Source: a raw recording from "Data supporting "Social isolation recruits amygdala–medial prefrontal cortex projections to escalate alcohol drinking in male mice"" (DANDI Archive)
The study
The authors image neurons of the basolateral amygdala or medial prefrontal cortex in male mice, before or during social isolation, in a cued drinking task and a resident-intruder task. They ask how isolation and the amygdala-prefrontal pathway affect alcohol drinking and neural responses to alcohol and social contact.

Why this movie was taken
It is one of many sessions, not picked for what it shows. Male C57BL/6J mouse M2-3, before isolation, moves freely in its home cage with an unfamiliar juvenile, added roughly 60 s before the clip and present throughout. Prelimbic cortex expresses GCaMP7f (brighter when a neuron is active), imaged by one-photon miniscope through a GRIN lens. Amygdala neurons were given red-light-activated Chrimson, but this day had no stimulation. Left: background-filtered fluorescence. Right: each pixel minus its 25th percentile in this clip, a difference in raw units, not dF/F; a steady signal disappears there. Each frame averages 3 raw frames, about 0.3 s apart, for 59.7 s. No motion or bleaching correction was applied by those preparing the clip. Behaviour is not shown, contact times are not stored, and the scale is not recorded.

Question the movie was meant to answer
Does activity of prelimbic neurons change while a juvenile is present, and if so, where in the field and when?

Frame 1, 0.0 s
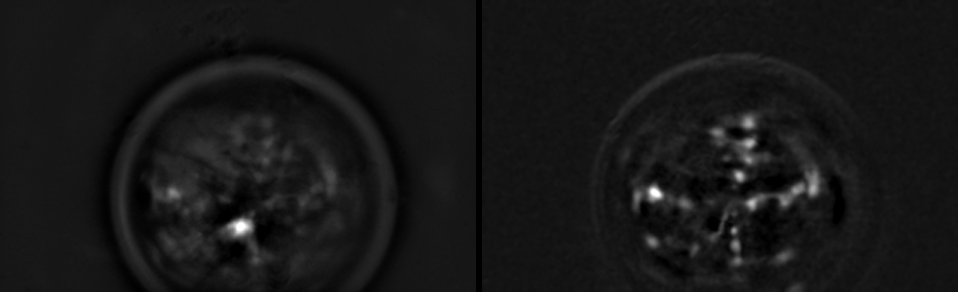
Prelimbic neurons, imaged through the end face of a GRIN lens, are being watched while their mouse shares its cage with an unfamiliar juvenile. Prelimbic cortex combines amygdala, hippocampal and thalamic input and helps guide social behaviour (PMC8313241); in another miniscope study, separate prelimbic subsets rose or fell during social contact (PMC11424234). When a neuron fires, calcium enters through voltage-gated channels and GCaMP7f brightens within a fraction of a second. After visual stimulation in other mice it halves in about 0.3 s (PMC10060165), but in two companion recordings from this study bright episodes take about 4-5 s to halve, so a signal lasting several seconds need not mean continued firing. Amygdala inputs are not being driven today, so any activity is the animal's own.

The juvenile has been present for about a minute, so this is no pre-contact baseline. Several compact, soma-like spots exceed their own low level, strongest near one side of the lens and in a cluster above its centre, consistent with a scattered subset of active neurons. The brightest body near the centre nearly vanishes in the difference view, so its fluorescence is mostly steady: perhaps strong expression, high resting calcium or autofluorescence. A thin curved line at its edge, and the faintly visible lens rim, suggest the tissue is slightly displaced, so some apparent activity may be movement. Spots that rise and decay independently would support firing.

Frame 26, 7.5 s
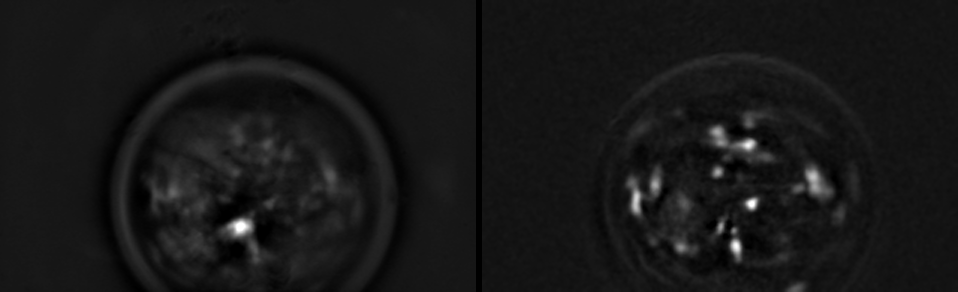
Prelimbic activity is passing between cells rather than rising or falling as a whole. Two somata, one above the lens centre and one near it, dominate: both climb until about 5 s, which suggests several seconds of repeated firing, and lose over a third of their rise by 7.5 s. The strong soma near one side halves in about 4 s, the pace expected of calcium clearing after a burst. Just above the centre, one soma dims while its neighbour brightens, peaking around 4 s; both are visible at 2.4 s, so this is two cells rather than one that slid. Another in the lower part flashes twice, near 1.2 and 5.1 s, and one below the centre climbs from about 5 s to a plateau by 7 s. Such independent timing supports real firing, since tissue movement would shift neighbours together.

The elongated far-side signal rises to a peak at 3.9 s and again near 7 s while the dark crescent beside it persists, so it is probably at least partly neuronal. A streak at the opposite, near-side rim climbs smoothly from 6 s although the lens rim shifts back and forth, which also favours calcium. The thin band joining the central soma to the far side fades within 5 s and stays ambiguous. Without contact times, none of these changes can be tied to the juvenile.

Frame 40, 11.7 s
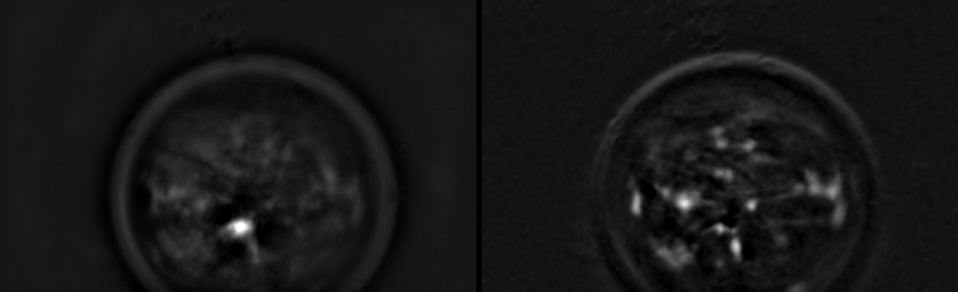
Prelimbic activity is shifting to a different small set of cells. The streak at the near-side rim peaks at 8.4 s and then fades smoothly while the lens rim shifts, so it is probably a neuron distorted by the lens edge. Between the lens centre and that side, a soma brightens in two steps, at about 8 s and again from 10.2 to 11.7 s, when it becomes one of the strongest signals. Two steps fit successive spike trains better than one burst. A soma below and beyond the centre appears around 7.5 s, peaks at 9.0 s and has halved by 11.7 s, closer to a single train. Near the centre, another soma starts to climb from about 10.5 s.

Meanwhile, the strong soma above the centre, the central soma and the one below it fade gradually, the first two halving in about 5 s, slow enough to be calcium clearance alone. Their shared decline could also include a small focus change: the lens rim strengthens at 8-9 s and again after 11 s, while a dark patch grows beside the steady bright body. The two-step soma is already brighter at 10.2 s, when the rim is faint, so displacement alone does not explain it, though it may exaggerate the final jump. The diffuse lower patch remains doubtful.

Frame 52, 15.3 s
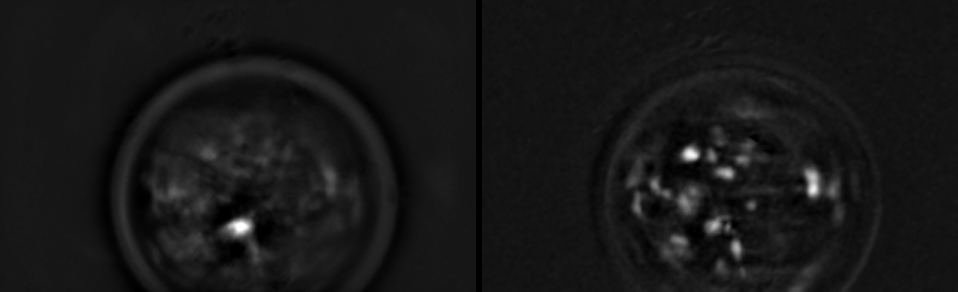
Several prelimbic neurons have just been recruited above the lens centre, while one active earlier falls back. The strongest, above and to the near side of the centre, is barely detectable at 11.7 s and climbs to a peak near 14.7 s, with only slight dimming afterward. A soma closer to the centre climbs over nearly the same seconds, peaking at about 14.1 s, a small one between them appears at 12.3 s, and a fourth just above the centre rises at 13.8-15.0 s. Ramps of more than 2 s suggest trains of spikes adding calcium faster than the cells clear it. The rim stays nearly constant during most of the main climb, and the soma remains bright when the rim fades at 15.3 s, so displacement is an unlikely cause.

The elongated far-side signal consists of two parts with different timing: the lower climbs from 12.6 to 14.7 s, the upper from 13.5 to 15.3 s. They are probably two active cells distorted by the lens edge. The two-step soma dims steadily, but its compact core dissolves into a diffuse patch as the rim fades, so displacement may have added to its earlier peak. The streak beside the steady bright body also changes shape then, and is probably movement.

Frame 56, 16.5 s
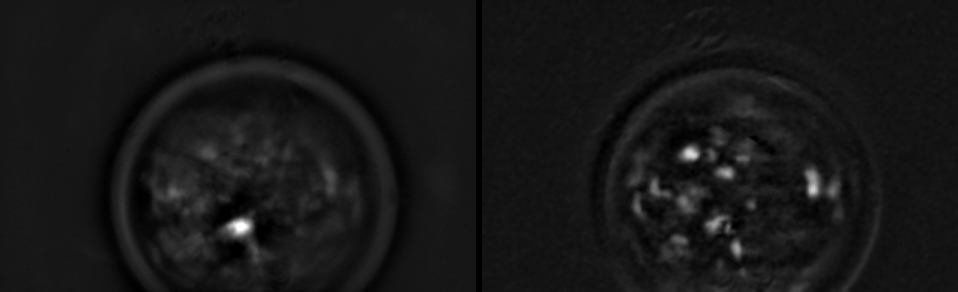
Prelimbic activity is mostly holding in the same cells and beginning to ebb, with no clear new recruitment in the upper field. The recently recruited soma above and to the near side of the lens centre stays compact and only slightly dimmer, even as the lens rim brightens abruptly at 15.9 s and then changes again. That persistence through a displacement strengthens the case for real calcium, kept up by continued firing or, just as plausibly, still being cleared after a strong train.

Its small neighbour toward the centre dims more, and so does the diffuse patch left by the two-step soma, as would be expected if their firing has stopped. Part of this decline could still be the shift, because the lower patch and the streak at the lower rim weaken most around the same jump.

Near the far side, both parts of the elongated signal are past their peaks and dim together. The fainter spot beside them, toward the rim, has been fading since about 13 s, and its small rebound at 16.2-16.5 s follows the displacement, so it is not a new recruitment. On the near side, a soma brightens within a single frame at 16.5 s, too briefly so far to separate firing from movement.

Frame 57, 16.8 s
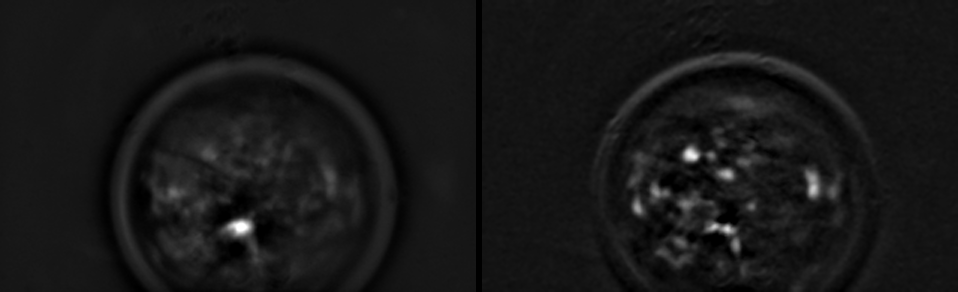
Prelimbic activity did not clearly change in this 0.3 s. The mouse probably made an abrupt movement that jolted the tissue, lens or camera. Several separate somata shift slightly in the same direction as the upper lens rim brightens sharply, and neurons do not move together like that when they fire.

The recently recruited soma and the one near the lens centre stay compact and almost equally bright through this jolt, so their GCaMP7f signal probably reflects calcium still raised by recent or continuing firing. The recruited soma's small neighbour also persists, so part of its earlier dimming may have been displacement rather than the end of firing. The main far-side signal holds too.

By contrast, the diffuse patch left by the soma that climbed earlier, and the lower patch, break into irregular pieces, and a bright edge forms along the steady body. These changes appear with the jolt and are best read as misalignment, not recruitment.

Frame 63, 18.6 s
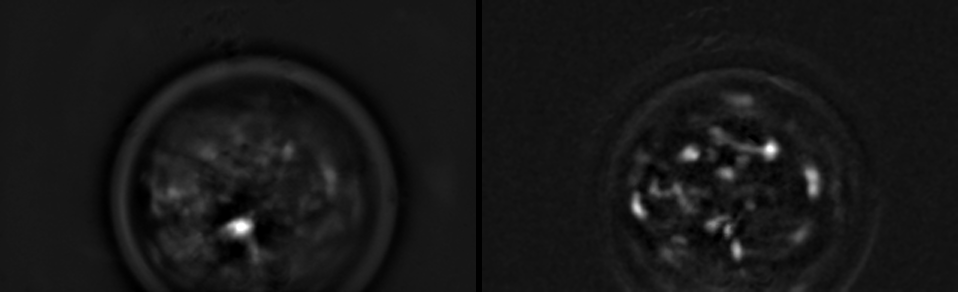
A prelimbic neuron with no clear signal at 16.8 s has been recruited above the lens centre, toward the far side. Its soma is faint at 17.4 s, then climbs at each step to become the strongest difference signal by 18.6 s. The jolt has largely settled by 17.7 s and the rim stays faint through most of the climb, so a strong spike train is the likely cause. A thin curved process running from the soma toward the centre brightens along with it. This is probably a dendrite, where back-propagating spikes can also admit calcium, though a vessel edge or another cell's neurite could look similar.

The earlier recruited soma dims slowly, as expected while calcium is being cleared. The spot beside the far-side signal simply continues its earlier fade. On the near side, the soma that was bright at the start, and the streak at the rim beside it, both rise at 18.3-18.6 s after the jolt has passed, so that group may be firing again. A branched line below and to the near side of the centre appears abruptly at 18.0 s; its origin is unclear.

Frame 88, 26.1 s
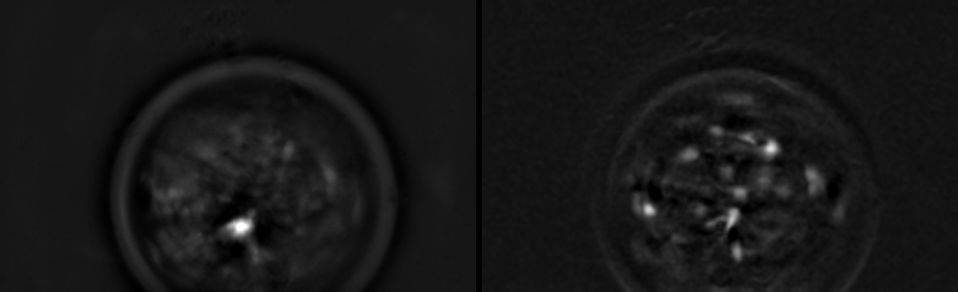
One prelimbic neuron fires in what look like two successive trains while several others join. The soma recruited above the centre, toward the far side, peaks near 19.8 s, loses about a quarter of its rise by 22 s, rebounds at 23.4 s, then dims; the dip shows in the filtered fluorescence because the difference view is clipped there. The curved process dims and recovers with it, which supports the dendrite reading, though blur from the bright soma or the rim shift near 23 s may contribute. The compact spot at its other end persists and may be a separate cell.

Below that soma, a second neuron climbs from about 19 s, peaks around 22 s, then fades over several seconds, as after a spike train. The near-side soma that was bright at the start peaks again at 19.2 s and halves in about 2.4 s. The branched line fades to almost nothing by 22.2 s, without clarifying its origin.

Just below the near-side soma, another climbs steadily from 23.7 s, and a spot near the centre appears after 25.5 s. Paired dark edges show some displacement, but the rim offset is steady from 24.9 to 26.1 s while both keep brightening, so recruitment is likelier.

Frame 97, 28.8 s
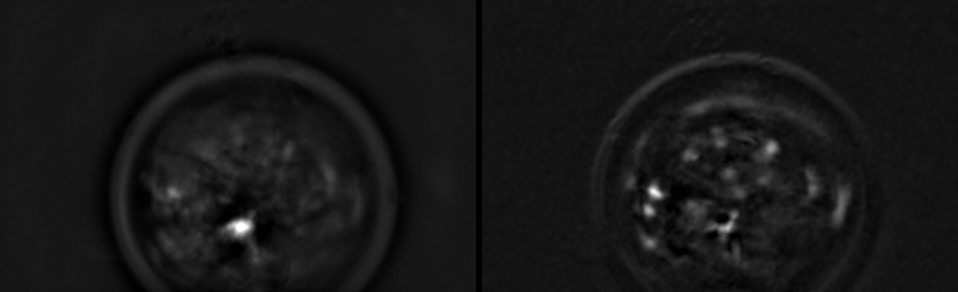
Prelimbic activity is moving toward the near side of the lens, where a neuron has fired again. Its soma is absent at 26.7 s, faintly visible at 27.0 s and climbs to become the strongest difference signal by 28.8 s; it also stands out in the filtered fluorescence. It lies where a soma was bright at 0 s and at 19.2 s, so this is probably the same cell being reused. The rim is faint at both 27.0 and 28.2 s, so displacement alone is unlikely to explain the rise, and a spike train is probable. A fainter soma well below it, and one just under the compact spot at the curved process's inner end, emerge over the same period.

The soma above the centre dims gradually, at a pace that calcium clearance alone could give. The soma just below the near-side cell and the spot near the centre both peak by about 26.4 s and then fade over seconds, each as after one train.

At 28.8 s the rim brightens and the signal beside the steady body breaks up around a dark core, so that last change is probably movement.

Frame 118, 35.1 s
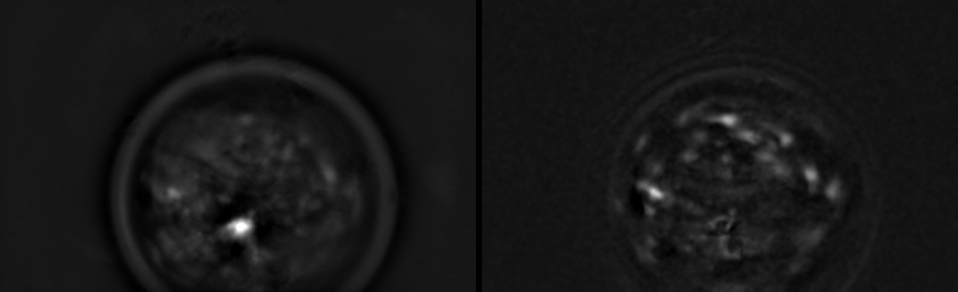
Prelimbic activity is at its sparsest so far: the strongly bright area is about a third of what it was in the first 24 s. The steady body keeps its brightness, so a loss of focus is an unlikely reason; fewer cells are probably firing strongly. What remains shifts among neighbours in the upper field. From 29 s a signal brightens just below the long-active soma, close enough to merge with it, while that soma and the neuron farther below that peaked near 22 s keep fading. A neighbour nearer the rim peaks at 31.5 s and has halved by 33 s, and a soma above the centre, which had also been active near 1.5 s, peaks at about 32 s. These staggered rises and decays fit separate short spike trains.

Near the upper rim, a new soma starts at about 33.3 s and is stronger at 35.1 s, also in the filtered fluorescence, so recruitment is likely. The near-side soma dims by 34.2 s, then returns abruptly as the rim jumps at 34.5 s. It keeps climbing after the rim has settled at 35.1 s, so renewed firing is likelier than displacement despite its dark edge. The far-side signal also brightens smoothly from about 32.7 s, again as a calcium signal would.

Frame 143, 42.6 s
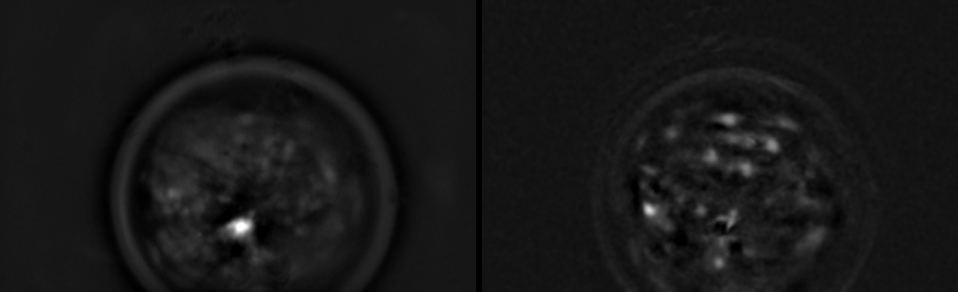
Prelimbic activity is returning to neurons that were active earlier, while the soma near the upper rim fades slowly. That cell peaks at 36.3 s, rebounds slightly near 40 s and is still above half its peak at 42.6 s, slower than most cells here, so some firing probably continues. The soma above the centre and toward the far side, long active around 18-25 s, brightens again by 39.0 s and peaks near 40.2 s. Beside it, the soma that dominated the first seconds rises again from 39.9 s and peaks at 40.8 s, and a neighbour below strengthens over the same seconds. All outlast the fading of the rim by 41.4 s, favouring spike trains over displacement.

The near-side soma holds until about 36.3 s and then halves in about 3 s, as after a train. As it fades, the soma just below it, which had peaked near 26 s, rises from 39.6 s and stays near its peak through 42.6 s, suggesting repeated firing. The far-side signals peak near 35.7 s and fade.

By 42.6 s a cell above the centre and toward the near side, first active at 12-16 s, is bright again, and a spot appears below the steady body. The streak on that body arises with dark edges and is probably movement.

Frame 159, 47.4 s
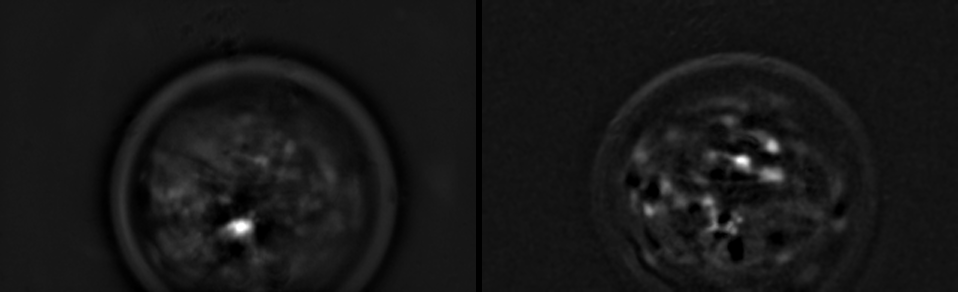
Prelimbic activity is concentrating in three neighbouring somata above the lens centre, toward the far side, while the upper-rim and near-side cells subside. The middle one climbs from about 43.8 s, before the largest displacement, to become the strongest signal by 46.5 s, and the filtered fluorescence shows it too. The lower neighbour, faint at 44.1 s, rises from about 45 s and is already fading by 47.4 s. The upper member is the soma active around 18-25 s and 40 s; it dims at 45.0 s and rebounds to a peak at 46.5 s. A large displacement shifts the rim at 45.0-45.9 s and may shape that dip and rebound, but all three remain bright once it largely resolves at 46.5 s, favouring spike trains. The middle cell leads by about a second, so a shared input or local excitation could link them; with one-photon imaging, light spread between neighbours is also possible.

Beside the upper-rim soma, another neuron appears at 43.5 s, peaks around 44.7 s and halves in about 2 s, like a short train. The spot below the steady body peaks at about 43 s and decays steadily, so it too may be a cell. The dark patches around it and near the near-side rim suggest incomplete tissue realignment, not inhibition.

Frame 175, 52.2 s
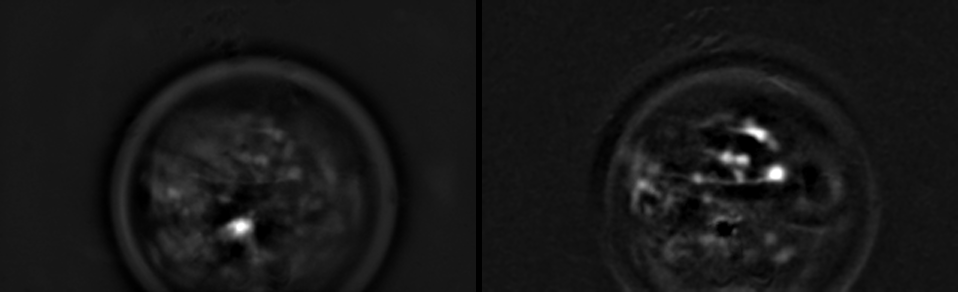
Prelimbic activity is passing from the middle to the lower of the three neighbouring somata above the lens centre. The middle cell peaks near 49 s and then dims, having lost about two fifths of its rise by 52.2 s. The lower one, which had faded since about 47 s, turns upward at about 48.9 s, while the middle cell is still at its peak, and overtakes it by about 51.3 s, when the rim is faint, so a second spike train is likely. Its change from a diffuse to a compact spot could include better focus or a second, nearby cell.

Beside the middle soma, a near-side neighbour emerges by 50.7 s and nearly matches it by 52.2 s; it was also active near 1.5 and 32 s. Next to the upper member, toward the rim, a separate neuron climbs in two steps, from about 47.7 s and again from 50.4 s, while the upper member itself fades, so the upper signal becomes a band whose brightest part shifts.

A long thin line strengthens alongside the lower soma as that cell brightens. It could be a neurite, but its length and the dark band beneath it leave a displaced vessel edge possible. The far-side ring and the fragmented near-side spots look like movement.

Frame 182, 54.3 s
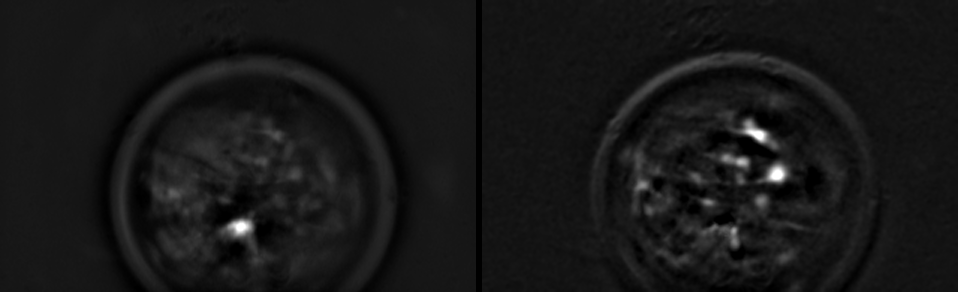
Prelimbic activity holds in the lower soma and grows in the upper band above the lens centre, while the pair between them slowly quiets. The lower soma is compact and bright throughout, even as the rim fades and then brightens on its opposite edge, which weighs against a focus change as the cause. It peaks near 52.8 s and is only about a tenth down by 54.3 s, as if its firing is just ending. The band's main soma keeps climbing and nearly equals it by 54.3 s, so that cell is probably still firing. The middle soma and its near-side neighbour dim together, the neighbour more, at a rate calcium clearance could explain.

Just to the far side of the lens centre, a soma faintly emerges by 52.8 s and strengthens smoothly to 54.3 s; another on the near side of the centre also brightens. Both may be newly recruited, but the rim shifts over the same seconds, so they need to outlast it.

The long thin line fades as the shift grows, which suits a displaced vessel edge. The fragments and upright streak around the steady body, and the scattered dark patches, also look like misalignment rather than firing or inhibition.

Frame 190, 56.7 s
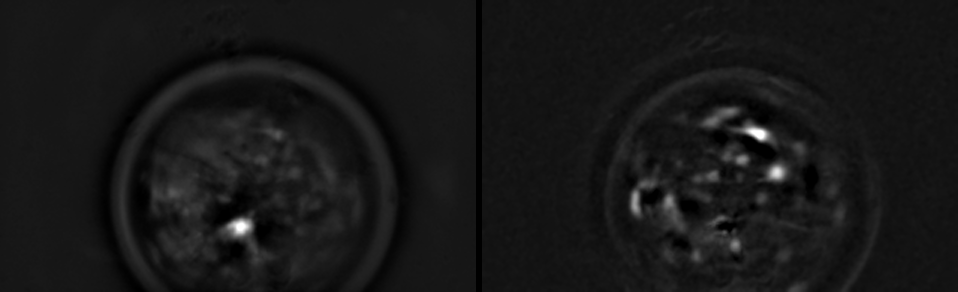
Prelimbic activity passes from the lower soma to the upper band above the lens centre. The lower soma loses nearly a third of its rise by 56.7 s, as expected if its firing has stopped and calcium is being cleared, while the band's main soma climbs to a peak near 55.5 s and is now the strongest signal. A weaker, elongated signal joins beside the band toward the near side and rim. It climbs from about 54.6 s and is strongest at 56.7 s; it could be one or two newly active neurons blurred together, but its streaked shape leaves displacement possible.

The middle soma's near-side neighbour fades further than the middle soma itself, so both are probably just clearing calcium. Below that pair, toward the near side, a small soma strengthens by 55.8 s and persists.

Of the two spots near the centre at 54.3 s, the near-side one is weak by 55.5 s. The far-side one fades smoothly over seconds even as the rim shifts back, as after a short spike train, so it is the likelier neuron. At the near-side rim, a curved bright edge brightens around a dark patch, so movement may shape it; the diffuse wedge beside it remains ambiguous.

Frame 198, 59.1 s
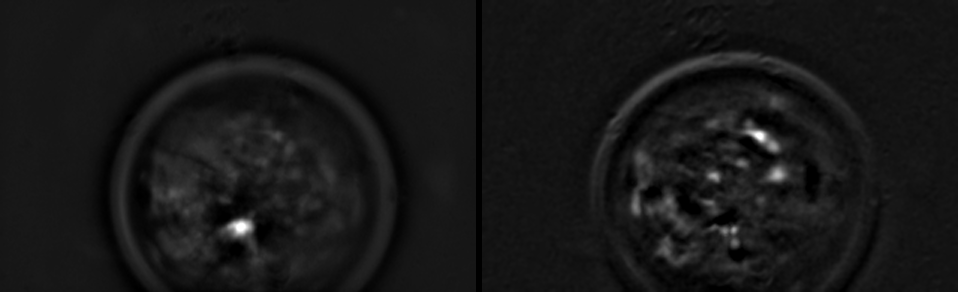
Prelimbic activity returns to a neuron used several times before. At the far-side end of the upper band, a faint tail strengthens from 57.9 s into a distinct spot by 59.1 s, at the place of the upper member that was active around 18-25, 40 and 46 s. The rim brightens as the spot first appears but has levelled off by about 58.2 s while the spot keeps climbing, so renewed firing is likelier than displacement. The band's main soma and the lower soma both ebb, each losing roughly a fifth of its rise over this interval, as expected while calcium is cleared.

The small soma below the middle pair, toward the near side, brightens further to a compact peak at 57.6 s and holds through 59.1 s. It stays bright at 57.9 s, when the rim fades, favouring a spike train.

The elongated signal beside the band dims abruptly at 57.6 s as the rim brightens, partly recovers at 57.9 s, then weakens again. Displacement therefore shapes it strongly, though its overall decline could include falling calcium. The diffuse patch at the near-side rim and the fragments around the steady body also follow the shift, so they are poor evidence of recruitment.

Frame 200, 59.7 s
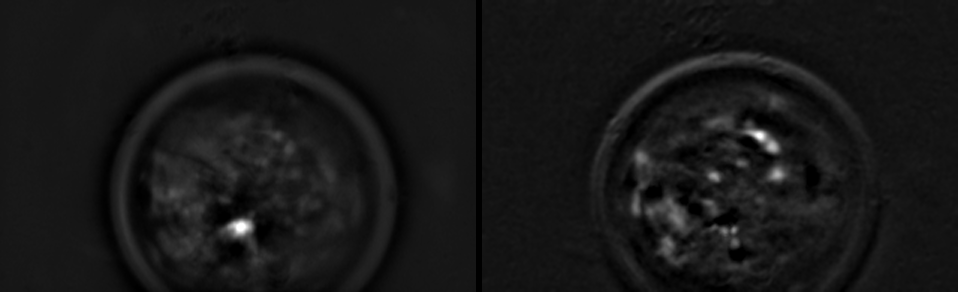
The reused prelimbic neuron at the far-side end of the upper band keeps gaining while the cells around it ebb. Its spot strengthens again by 59.7 s and the band's main soma dims slightly. The rim barely changes over this interval, which supports a spike train in that cell, although 0.6 s is short. The lower soma keeps fading slowly, consistent with calcium clearance, and the small soma below the middle pair holds.

At the near-side rim, the upper spot becomes more compact and the diffuse patch below it brightens. Neighbouring dark areas change shape too, so local tissue movement remains as plausible as recruitment.

Over the minute, small sets of neurons took turns, mostly above the centre and on the near side, and many were used more than once. Strong activity was also sparser overall from about 27 to 42 s, roughly a third of its early level, before partly recovering. Background filtering would hide a truly uniform change. Without contact times or a pre-juvenile baseline, neither the turnover nor the lull can be distinguished from ongoing activity unrelated to the juvenile.

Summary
Prelimbic neurons combine amygdala, hippocampal and thalamic input. Spikes admit calcium, so GCaMP7f brightens within a second or two here and then takes typically 4-7 s to halve. Over the minute, small sets of neurons took turns, and many fired again. At the start, a near-side soma and a cluster above the lens centre were bright. Somata above the centre climbed to peaks near 14-15 s; another, toward the far side, peaked at 19.8 and again at 23.4 s. Strong activity was then sparse from about 27 to 42 s, roughly a third of its early level, with near-side peaks at 28.8 and 35.7 s and an upper-rim soma from 33 s. From about 44 s activity gathered above the centre, toward the far side: a middle soma peaked near 49 s, a lower one near 53 s and the upper band near 55.5 s. At the end the soma of 19.8 s was rising again. Small displacements, largest at 16-17 and 45-46 s, dominated signals around the steady bright body, but explain less than a tenth of the frame-to-frame change in most of the strongest somata.

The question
Partly. Prelimbic activity does change while the juvenile is present: mostly above the centre and on the near side, with some at the far side, in episodes that rise over 1-4 s and decay over several more. The clearest recruitments rise or persist while the rim is faint or stable: 12.3-15.3 s, 17.4-19.8 s, 27.0-28.8 s and 48.9-52.2 s. The amount of strong activity also dips at 27-42 s and partly recovers, while the steady body keeps its brightness. Two companion sessions show dips of similar size, so the lull need not be social. The movie cannot show that the juvenile causes either change, because it has no pre-juvenile baseline or contact times. The difference view hides steady activity and clips the brightest cells, background filtering would hide a uniform change, and uncorrected movement leaves some edge signals doubtful.

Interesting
1. The same neurons are used repeatedly. One near-side soma peaks at 0, 19.2, 28.8 and 35.7 s, and one above the centre at 19.8, 23.4, 40.2 and 46.5 s and rises again at the end, each within a fraction of a soma's width of the same place. They may follow a recurring behaviour such as approach. High confidence in reuse, low in its meaning. Test: motion-correct, extract cells and align them to video of both mice.

2. Neighbouring somata above the centre become active in succession (43.8-55.5 s), each starting while the last is still bright. They may share input or excite one another, but one-photon light spread could mimic this. Low to moderate confidence. Test: two-photon imaging, and comparing correlation with distance against time-shuffled traces.

3. Fluorescence decays far more slowly than the 0.3 s half-decay of GCaMP7f after visual stimulation (PMC10060165), and similarly in two companion recordings. Long trains, strong calcium buffering or neighbouring light could each cause this, so a bright soma cannot be read as a firing one. High confidence in the slow decay, low in its cause. Test: spike inference checked by electrophysiology at the recording's frame rate.

